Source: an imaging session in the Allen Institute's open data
# One set of cells for the picture, another for its disappearance: upper visual cortex in a mouse that quit its task

When a well-known photograph flashes in front of this mouse, a few excitatory neurons in its primary visual cortex answer within a tenth of a second. When the photograph vanishes, a different few take over. They are about as numerous as the first group, they too prefer particular photographs, and they fire while the screen is blank. This patch of cortex therefore reports each picture twice, through largely separate cells.

After about 20 minutes the mouse stopped working for water, although it stayed awake and kept running. The pictures could still be read from its cortex almost perfectly. What faded, whether through lost motivation or simply with time, was the extra response that had marked a picture as different from the one before.

## The circuit and the experiment

Layer 2/3 of primary visual cortex receives visual input largely through layer 4 and passes its output to higher visual areas. Its excitatory cells fire sparingly, held in check by local inhibitory neurons, and their responses depend on what the animal is doing. Here 520 of them were imaged 31 times a second in a field of 350 by 400 µm, 175 µm below the surface, in a four-month-old male mouse.

The cells made GCaMP6s, a calcium indicator that brightens after spikes and dims over one to two seconds. Below, a "response" is the new fluorescence a cell adds, after discounting that afterglow and the glow of the neuropil, the surrounding mesh of axons and dendrites.

The mouse was head-fixed on a running disc. For an hour, one of eight photographs flashed for a quarter of a second, followed by half a second of grey, over and over. The picture changed 297 times, and licking just after a change earned water. Another 189 flashes were left out. The mouse knew these pictures from 20 earlier sessions. Five minutes of grey came before and after the task, and ten showings of a 30-second film ended the session.

All measurements below come from this one session. Other work is named where it is used, and the mechanisms are interpretations.

## Half of the picture cells fire after the picture has gone

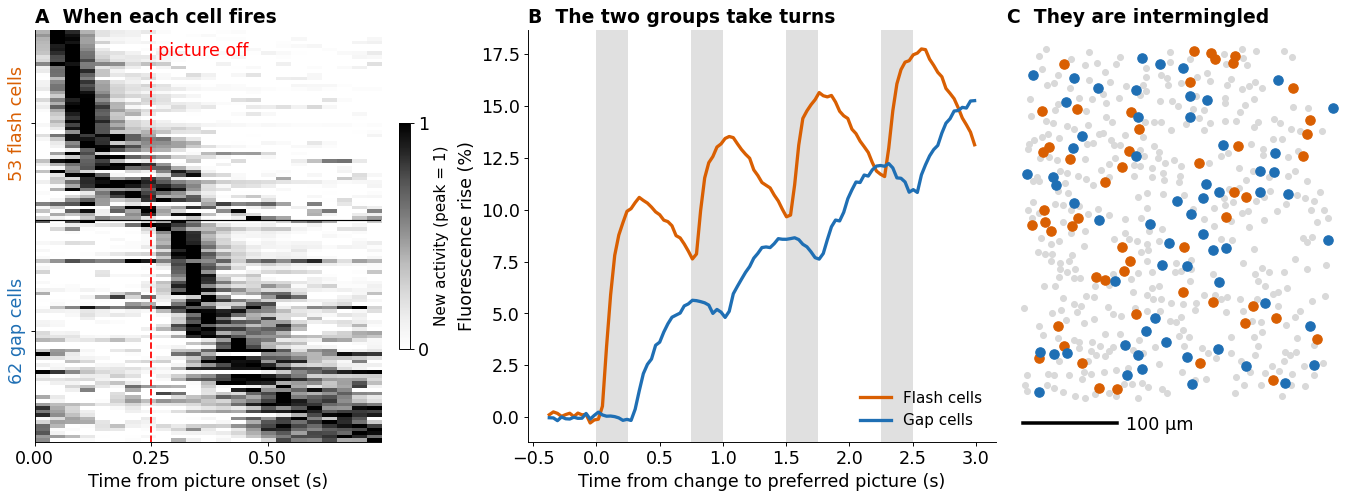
About half of all cells (252) had a detectable preference among the pictures. In 115, or 22%, the preference was strong: picture identity explained over a quarter of the variation in their activity from one run of repeats to the next, and their distinct calcium events confirmed it. On fluorescence alone about 180 would qualify, but none did when the picture sequence was shifted in time. I call the 115 the picture cells.

They divide by timing (panel A, each cell with its preferred picture). Fifty-three **flash cells** gave most of their response while the picture was on, and 62 **gap cells** gave most of it in the grey that followed. Only 18 of the 115 split their response more evenly than three to one, and 93% kept the same class in both halves of the hour. Every picture had cells of both kinds.

Flash cells began to brighten 50–80 ms after the picture appeared. Gap cells, on average, did nothing during the first flash of their picture, then began about 60 ms after it disappeared (panel B, flashes shaded). The typical flash cell was halfway to its peak 0.11 s after picture onset, the typical gap cell at 0.40 s. Gap responses also lasted longer. Near the end of the gap, 38 of the 62 gap cells were still brightening, against 5 of the 53 flash cells. Once a picture had been repeated a few times, the two groups gave responses of about equal size.

A slow indicator cannot produce this alternation, and the count of gap cells stayed between 59 and 64 under different assumptions about afterglow and neuropil. Gap cells also responded when the mouse neither ran nor licked, and average gaze barely moved with the flash cycle.

Garrett and colleagues (2020, eLife) noted that excitatory cells in this task sometimes respond after a picture ends. In this field such cells make up half of the strongly selective population. Their sharp start suggests a visual cause. Removing a picture darkens its bright regions and brightens its dark ones, so to the retina it resembles a brief negative of the picture, which would suit a different set of cortical cells. The long tail could come from a retinal afterimage, rebound from inhibition or local recurrent excitation. The recording cannot choose among these.

## A few scattered cells carry each picture

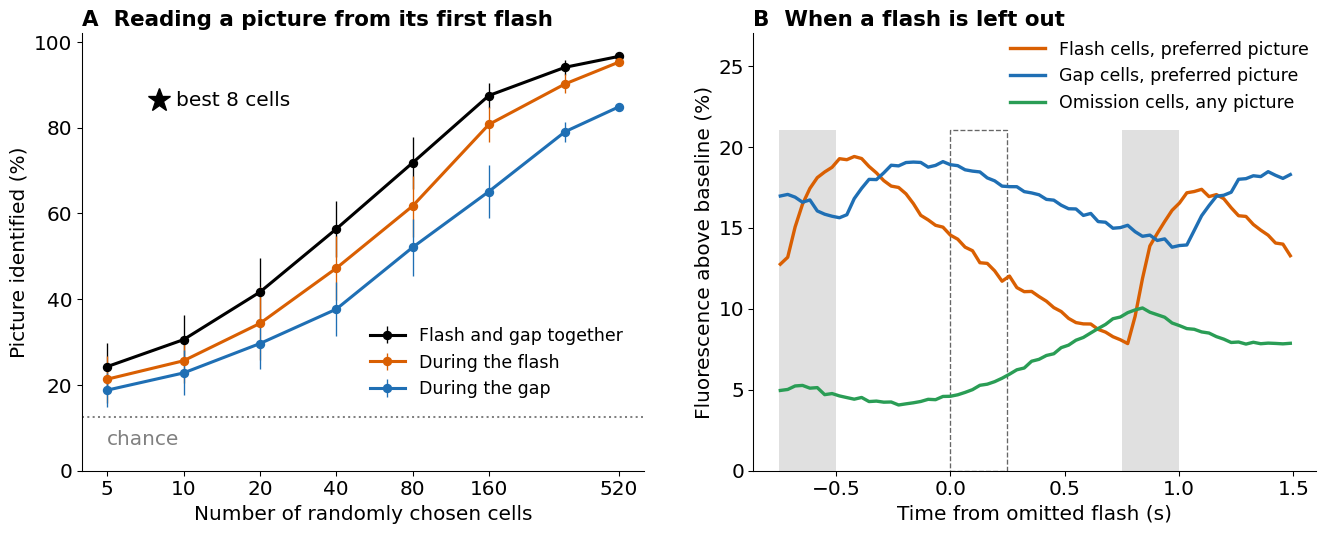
Each picture was the favourite of only 9 to 22 picture cells, or 2–4% of the population. Two thirds of picture cells responded to no other picture at even half strength. Strength was very uneven: twelve cells supplied 47% of the group's summed response.

That unevenness sets how many cells a downstream reader needs (panel A). From the first flash of a new picture and its gap, the whole population identified the picture on 97% of held-out trials, where chance is 12.5%. Twenty random cells managed 42%, 80 managed 72% and 160 managed 87%. Eight well-chosen cells, one per picture and selected on other trials, also reached 87%. A readout with the right eight inputs would do as well as one sampling 160 blindly. The information is not confined to the best cells, however. The 405 cells outside the picture group together reached 90%, and the neuropil alone 88%, so some of that weak signal may come from surrounding fibres.

The flash alone gave 95% and the gap alone 86%, but they used different codes. A readout trained on the flash scored only 18% in the gap, and the reverse scored 25%.

The cells formed no visible map (panel C of the first figure). Picture cells 20–80 µm apart shared a favourite in 13.0% of pairs, against 12.7% by chance, and flash and gap cells were equally well mixed. Flash-to-flash fluctuations were only weakly shared, with correlations of 0.017 at 20–40 µm and 0.004 beyond 250 µm, or 0.04 and 0.02 if a little less neuropil glow is discounted. This fits the known intermingling of preferences in rodent visual cortex, where a cell's particular inputs probably matter more than its position.

## The trace of a picture fades within a second

The task requires the mouse to compare each picture with one that vanished half a second earlier. Gap cells hold the needed information, so they are a tempting candidate for that memory.

Omitted flashes show how long they hold it (panel B above, omission dashed). Their new activity fell to about half in the second quarter-second after a picture ended, and to about a fifth in the third. What remained after that was hard to tell from the indicator's afterglow. In the last quarter-second of the normal gap after a first flash, new activity in the population still identified the picture 47% of the time. In the quarter-second where an omitted flash should have been, the figure was 24%. A faint remnant lingered a little longer, and by about a second after the picture ended, identification was at chance. Flash cells did not fire for the missing picture, so there was no sign that they recreated an expected image.

The trace thus reaches the next flash, though much weakened. Nothing here shows that the mouse used it. Gap activity before a change was, if anything, weaker before hits than before misses, a difference that was not reliable once running speed was allowed for. Hu and colleagues (2021, PLoS Computational Biology) found that a model storing the last picture in depressed synapses matched mice in this task better than one using persistent firing. A fading response to the picture's disappearance is compatible with their account.

## Cells that seem to notice omissions start too early for surprise

About 25 cells, or 5%, became reliably more active when a flash was omitted (green in panel B). They added about five times as much fluorescence as in an ordinary cycle, and the effect held on omissions not used to pick the cells. Nine were gap cells and none was a flash cell.

Their timing does not look like surprise. They began to climb about 0.2 s before the missing flash was due, as they did in ordinary gaps, continued smoothly through that moment, and were cut off by the next real picture. Their omission response was as large after the mouse quit as before.

Only some of them favoured a blank screen as such. The group averaged 9 and 11 calcium events a minute in the long grey periods before and after the task, against 5 during it, but five cells supplied about 70% of the events on grey. The typical cell produced two or three a minute in either setting. Nearly all were more active during an omission than on the long grey screen, and the group's rate then reached about 19 a minute.

The simplest reading is that pictures inhibit these cells and an omission gives them longer to escape. Because they overshoot their level on steady grey, something more is probably involved, such as rebound from that inhibition or a drive that builds between flashes. Electrical recordings in this task likewise show cortical firing that ramps without interruption through an omission (Nitzan and Buzsáki, 2025, Science Advances). Inhibitory VIP neurons, which can release excitatory cells by silencing other inhibitory cells, ramp in a similar way between familiar pictures (Garrett and colleagues, 2020). That they drive these cells is a guess.

## When the mouse quit, the response to change shrank

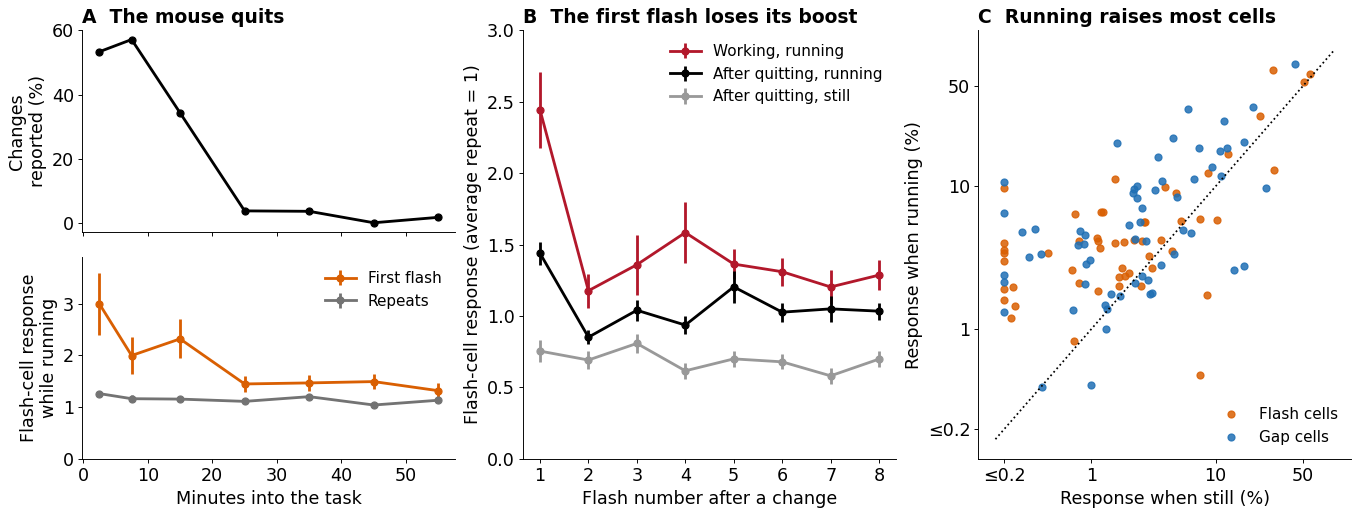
In the first 20 minutes the mouse reported 28 of 64 changes (44%). It often licked too early but was not just guessing: after a pause in licking, it started again on 37% of changes and 15% of repeats. From minute 25 onward it reported only 4 of 201 changes (panel A). It did not appear drowsy. It still ran 57% of the time, and its pupil was 19% wider in the last ten minutes than in the first ten.

Comparing only moments when the mouse was running, flash cells responded to a much-repeated picture almost equally in the two periods, at 1.18 and then 1.13 times their session average. The population identified a new picture from the flash alone with 97% accuracy in both.

The first flash of a new picture was another matter (panel B). While the mouse worked, it evoked 2.1 times the response to a repeat. After the mouse quit, it evoked 1.3 times, and only 1.1 times if the mouse was also standing still. The first-flash response fell in 38 of the 53 flash cells, and clearly for five of the eight pictures. The population became worse at telling a change from a repeat, dropping from 0.87 to 0.79 on a scale where 0.5 is chance and 1 is perfect.

Gap cells marked a change in the opposite way. While the mouse worked, their response after the first flash was only about 0.4 times that after a repeat. After it quit, the figure was 0.9. Early in the session, then, a change tipped the balance from the cells that report a picture's disappearance towards those that report its arrival.

The working mouse usually braked sharply at a change, but neither braking nor licking explains the boost, which was just as large on the 18 early changes that it ran through without licking. Gap responses were still halved on such changes. The early boost also survived allowance for how long ago each picture had last been seen. Steady repeat responses argue against bleaching or loss of focus.

Part of the boost is probably recovery from adaptation. After the mouse quit, a single omitted flash strengthened the flash cells' next response about as much as a change did (1.39 against 1.44 times average). While it worked, a change did more than an omission in these cells (2.44 against 1.72), though not in the population as a whole. My guess is that feedback or neuromodulation amplifies fresh input while the task matters, leaving a smaller, passive effect afterwards.

Two things limit this reading. The boost was not detectably larger on hits than on misses, so nothing ties it to individual decisions. That test is weak, because trials were few and the mouse may have noticed many changes it failed to report: it at least halved its speed on 18 of 36 early misses, against about a tenth of repeats. And the mouse quit only once. Lost motivation cannot be separated from habituation over the first 20 minutes, or from the widening pupil, whose sizes in the two periods barely overlapped.

## Running doubles the typical picture response

After quitting, the mouse alternated between running and standing, which exposes the effect of locomotion with almost no rewards involved. Running increased the preferred-picture response in 91 of the 115 picture cells (panel C). The median cell doubled its response, flash and gap cells alike, and the summed response rose 1.6-fold. Seven cells went the other way and lost more than half. These differences were stable traits, with a rank correlation of 0.71 between two separate stretches of the session. Among all 520 cells, running reliably raised overall activity in 17% and lowered it in 3%.

The effect saturated early. Flash-cell responses were 0.69 times average at rest, 0.95 at a slow walk, 1.14 at 10–25 cm/s and 1.10 above 40 cm/s. The difference remained at matched pupil size and at matched gaze. Identification of a new picture from the gap improved from 76% at rest to 96% during running.

Running mattered much more when there was something to see. It brightened the neuropil by 5% during the task and not at all on the grey screen, and its effect on cell bodies was weaker or absent on grey. This argues against a simple movement artefact and suggests that running amplifies visual input. Pakan and colleagues (2016, eLife) also found that the effect of running depends on visual context, in ways that release from inhibition alone does not explain.

## The quiet majority wakes up for a film

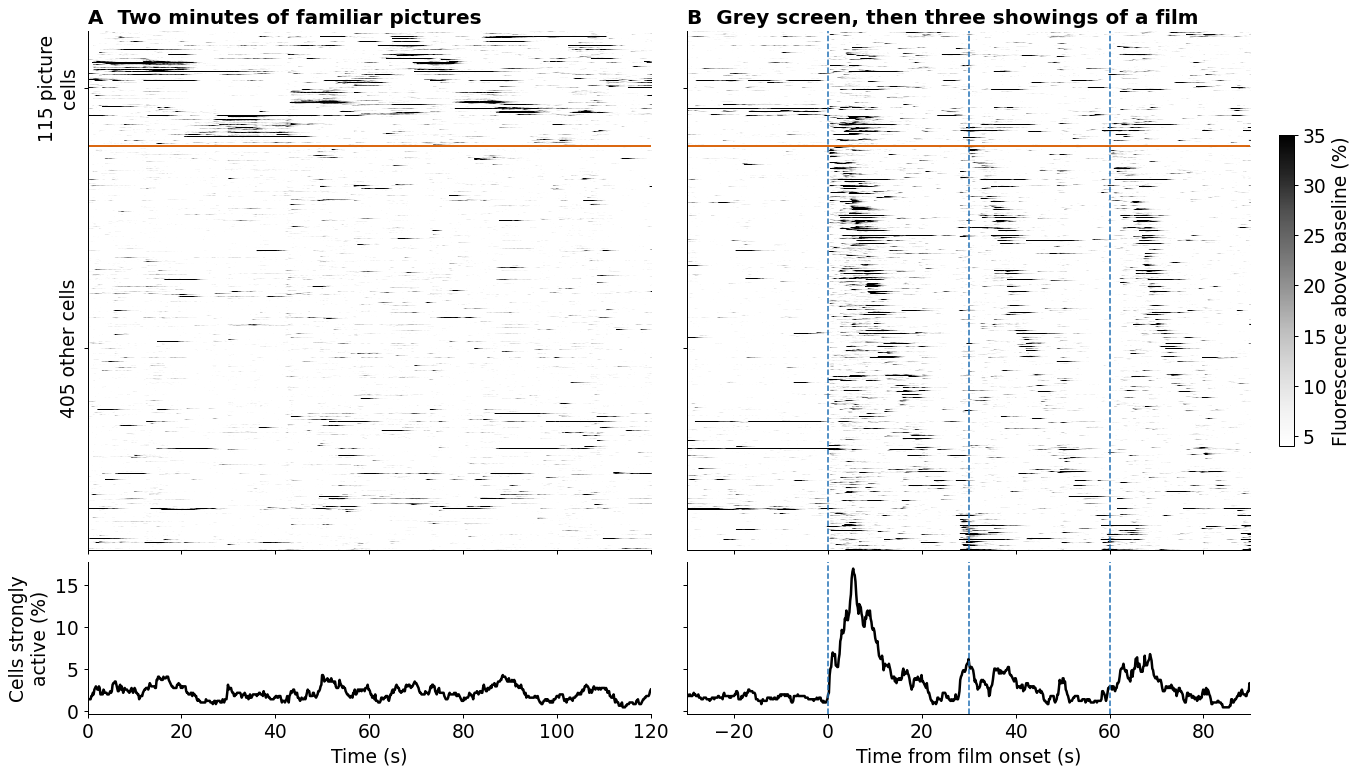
During the task, the 405 cells outside the picture group were strongly active, meaning more than 20% above baseline fluorescence, for only 1.0% of the time. That is the same as on the grey screen afterwards. The film raised it to 3.7%, while the picture cells, chosen for their responses in the task, fell from 5.5% to 3.2%. In all, 59% of cells followed the film reproducibly across showings, and cells outside the picture group did so at least as often as cells within it. The figure orders them by their preferred moment in later showings. Their near-silence during the task reflects what was on the screen, and is no sign of poor health.

The first showing was exceptional. Within ten seconds, 40% of all cells became strongly active. A typical ten seconds of the task recruited 8%, and the busiest about a fifth. On the second showing the same scenes recruited 18%, although running speed (34 and 36 cm/s) and pupil size were nearly identical. Later showings recruited 16–31%.

Some mouse lines carrying calcium indicators have brief seizure-like discharges (Steinmetz and colleagues, 2017, eNeuro), but this surge does not resemble one. It built over five seconds and largely followed the cell-by-cell sequence of later showings, with a correlation of 0.63. Probably the circuit had regained sensitivity during five minutes of grey, and was then met by motion and contrast it had not adapted to. Rest alone was not enough, since the first ten seconds of the task also followed grey and recruited only 9%. Familiar pictures are known to recruit fewer cells than unfamiliar ones (Garrett and colleagues, 2020). But a film also contains motion and far more variety than eight stills, so this contrast cannot be credited to learning alone.

## What this patch of cortex does

In this mouse, layer 2/3 represents a familiar picture with a small, stable, scattered group of cells, then marks its disappearance with a second group whose activity fades within a second. Running scales both groups up. The identity of the picture stays readable whether or not the animal acts on it. The emphasis on a change, a boost in the first group and a dip in the second, is strong only early in the session, when the animal is working. Whether training created so many gap cells, and whether motivation itself controls that emphasis, would take unfamiliar pictures and a mouse that returns to work to find out.

